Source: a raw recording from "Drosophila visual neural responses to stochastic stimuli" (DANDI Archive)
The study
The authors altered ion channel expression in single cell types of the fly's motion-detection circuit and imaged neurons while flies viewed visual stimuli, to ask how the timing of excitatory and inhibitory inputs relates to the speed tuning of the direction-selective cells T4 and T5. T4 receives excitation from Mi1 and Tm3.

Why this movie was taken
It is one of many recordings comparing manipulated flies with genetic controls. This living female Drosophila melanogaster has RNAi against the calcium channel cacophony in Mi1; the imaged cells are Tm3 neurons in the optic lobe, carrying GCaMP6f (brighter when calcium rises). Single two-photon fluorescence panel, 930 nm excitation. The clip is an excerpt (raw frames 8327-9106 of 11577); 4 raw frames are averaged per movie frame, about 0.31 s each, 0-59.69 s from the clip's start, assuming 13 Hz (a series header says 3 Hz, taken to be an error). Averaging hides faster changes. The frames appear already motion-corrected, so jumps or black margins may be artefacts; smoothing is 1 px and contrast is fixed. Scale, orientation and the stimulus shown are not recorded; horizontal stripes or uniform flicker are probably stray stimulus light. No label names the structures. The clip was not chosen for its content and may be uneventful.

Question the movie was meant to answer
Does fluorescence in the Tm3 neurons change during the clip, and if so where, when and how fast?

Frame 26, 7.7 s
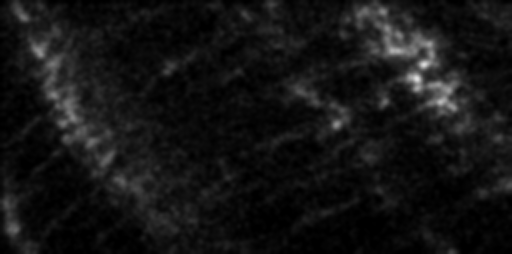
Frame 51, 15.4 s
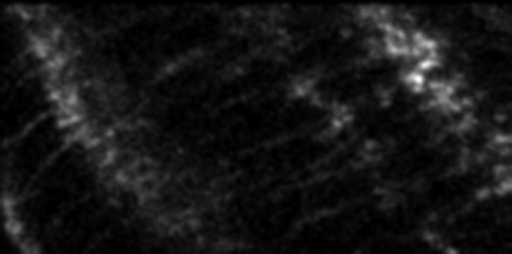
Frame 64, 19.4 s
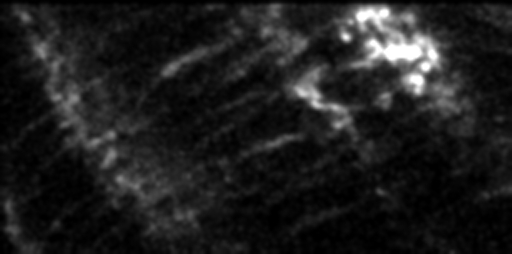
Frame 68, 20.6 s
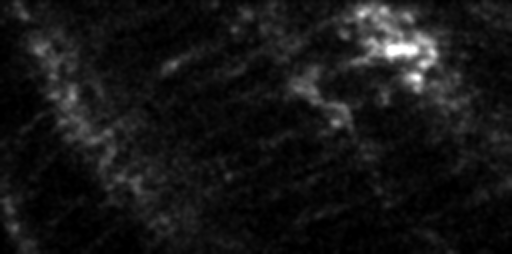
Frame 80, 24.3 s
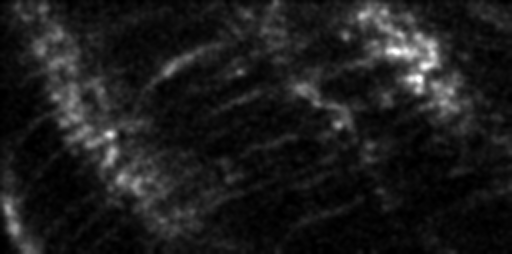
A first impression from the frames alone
Neighbouring Tm3 column groups alternate in roughly opposite halves of a 10 s cycle. Seen: the lower arbor switches on near 4.5, 14.2, 24.5, 34.5, 44.6 and 55.2 s. The upper arbor stands out near 9.8, 19.4, 29.8, 40.0 and 50.5 s, about 5 s later, often while the lower arbor is dark (10.2, 30.5, 51.1 s). Known: Tm3 is an ON cell, so a uniform flash should drive neighbouring columns together. Inference: the upper columns may see the part of the display that brightens when the stimulus ends, may rebound from surround inhibition, or may view a different stimulus region. A brain tilt locked to the stimulus could also favour each group in turn. The contents of the second half-cycle are the unexplained part.

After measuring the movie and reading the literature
Neighbouring Tm3 patches answer opposite edges of a cycle
In one of six flies, one patch of Tm3 nerve endings is brighter during one half of a repeating ten-second cycle, while the patch beside it flared strongly when that half ended in three of five cycles, perhaps because the two patches look at different parts of the scene.

Tm3 cells carry ON signals through the medulla to the motion detector T4. Here, in a fly with cacophony RNAi in Mi1, the lower arbor of the bright terminal row is brighter in one half of a cycle of about 10 s, in five of five complete cycles, also when the phase is taken from the other cycles. The period appears in all six flies opened. A stimulus of about 5 s alternating with rest is the simplest inference. Aligning to the stimulus log, mapping receptive fields and a red marker are the decisive tests; none could be run.

The neighbouring upper arbor does not hold a raised level through the other half. It flares as the lower arbor falls and is near baseline by about three seconds. The flare is clear at three of five transitions, weak at one and absent at one. Of nine upper rises above 20 %, the four largest start at a transition and five smaller ones do not. Alignment beats chance (p=0.006), though regions and phase were chosen after seeing the data. The flares run along columnar strands, arbor, inner patch and axons, with a sharp border. 'Opposite halves' is too strong: raw correlation is zero, quick fluctuations are shared (r about 0.46), and one inner patch follows both arbors.

Tissue motion was a serious rival, since registration margins cluster at transitions. Margins and left-layer shifts do not predict the flares out of sample, and the left layer keeps its fine pattern. Against this, a fit that included shifts measured over the arbor removed 46 % of its variance and left a positive correlation between arbors; brightness probably biases those shifts, but depth motion is not excluded. Averaging four frames cannot make a two-second columnar flare; the short excerpt limits us to five transitions.

The best reading is that the upper columns look outside or at the edge of the stimulus, or are dominated by surround inhibition, and respond when the active half ends. Different local stimulus content is the main rival. Neither the position nor the inhibition is shown. No other fly (0 of 5) has bright blocks rising at this transition, against 24 % here, though the same measure finds plentiful rises at the other transition. Neither of the two other RNAi flies shows it, so the RNAi is an unlikely cause.

The nearest paper opened kept only Tm3 regions positively correlated with 5 s flashes (PMC6845231), and opposite-sign Tm9 responses have been put down to receptive fields beyond the screen (PMC8371135). What remains is one sharp example in one fly. The source paper could not be opened.

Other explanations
1. Different stimulus content in different places (spatial pattern, or local brightening when the active half ends). FOR: sharp retinotopic border; unequal flares (3 clear, 1 weak, 1 absent). AGAINST: shared fast fluctuations; other flies fairly uniform. About 25 %. Untested without the log.
2. Tissue motion locked to the cycle, mainly in depth. FOR: margins cluster at transitions (44 vs 18 %); upper pattern changes in flares; a fit with arbor-region shifts takes 46 % of upper variance and leaves r=+0.29. AGAINST: margins and left-layer shifts predict nothing out of sample; no left margin during the 19 s rise; large margins away from transitions give no upper rise (0.214 vs mean 0.233); left-layer pattern unchanged. About 12 %.
3. Spontaneous or behaviour-linked activity falling at transitions by chance. FOR: five smaller rises away from them; one missed transition. AGAINST: four largest of nine rises at transitions; p=0.006, post hoc. About 10 %.
4. Mi1 cacophony RNAi. FOR: this fly has it. AGAINST: 0 of 2 other RNAi flies show it; two flies cannot rule it out. About 3 %.

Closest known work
Nearest opened: PMC6845231 (Molina-Obando et al. 2019). Same: Tm3 calcium under 5 s ON / 5 s OFF full-field flashes (10 s cycle); only Mi1 and Tm3 regions positively correlated with the stimulus were kept, citing Fisher et al. 2015, which implies others can occur. Differs: the passages read show no neighbouring opposite arbor and no offset flare. Left as new: one example, in one fly, of a spatially sharp border between Tm3 columns with a flare at the opposite transition in 3 of 5 cycles.
PMC8371135 (opened): a few Tm9 cells answer full-field flashes with the opposite sign, put down to receptive fields outside the screen. Same explanation; OFF-pathway cell.
PMC6823504 (opened): binary full-field stochastic stimuli with about 13 Hz imaging in Mi1, presented for 10 min; no 5 s alternation in passages read.
PMC13211874 (opened): 5 s + 5 s flashes; C2/C3 inhibition in the motion circuit, contacting Mi1; a candidate source of inhibition only.
PMC10882054 (opened): column heterogeneity in Tm9, not Tm3.
PMC7515906 (opened): no match in passages read.

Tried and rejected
Period search 4-20 s: 10.0-10.2 s in 6 of 6 movies. Strict antiphase: rejected. Sustained alternation of halves: rejected. In-plane motion as sole cause: not supported by margins and left-layer shifts; the fit with arbor-region shifts went the other way and is judged contaminated, not disproved. Held-out phase: lower 5 of 5, upper flare still 3 of 5 clear. Region shifts: unchanged in 5 of 5. Timing shifts of -0.6 to +0.3 s keep the three flares; +0.6 s loses the 19 s one (0.01), as expected for a steep rise. Flares in other movies: 0 of 5.
Projection, averaging, excerpting: single plane, no projection is stated. Averaging four frames cannot create a 10 s cycle or a local flare lasting 2 s, but hides onset order below 0.31 s. Stored motion correction could in principle create shifts, not a columnar flare. The excerpt gives only five transitions of a much longer recording, so 3 of 5 may not represent it.

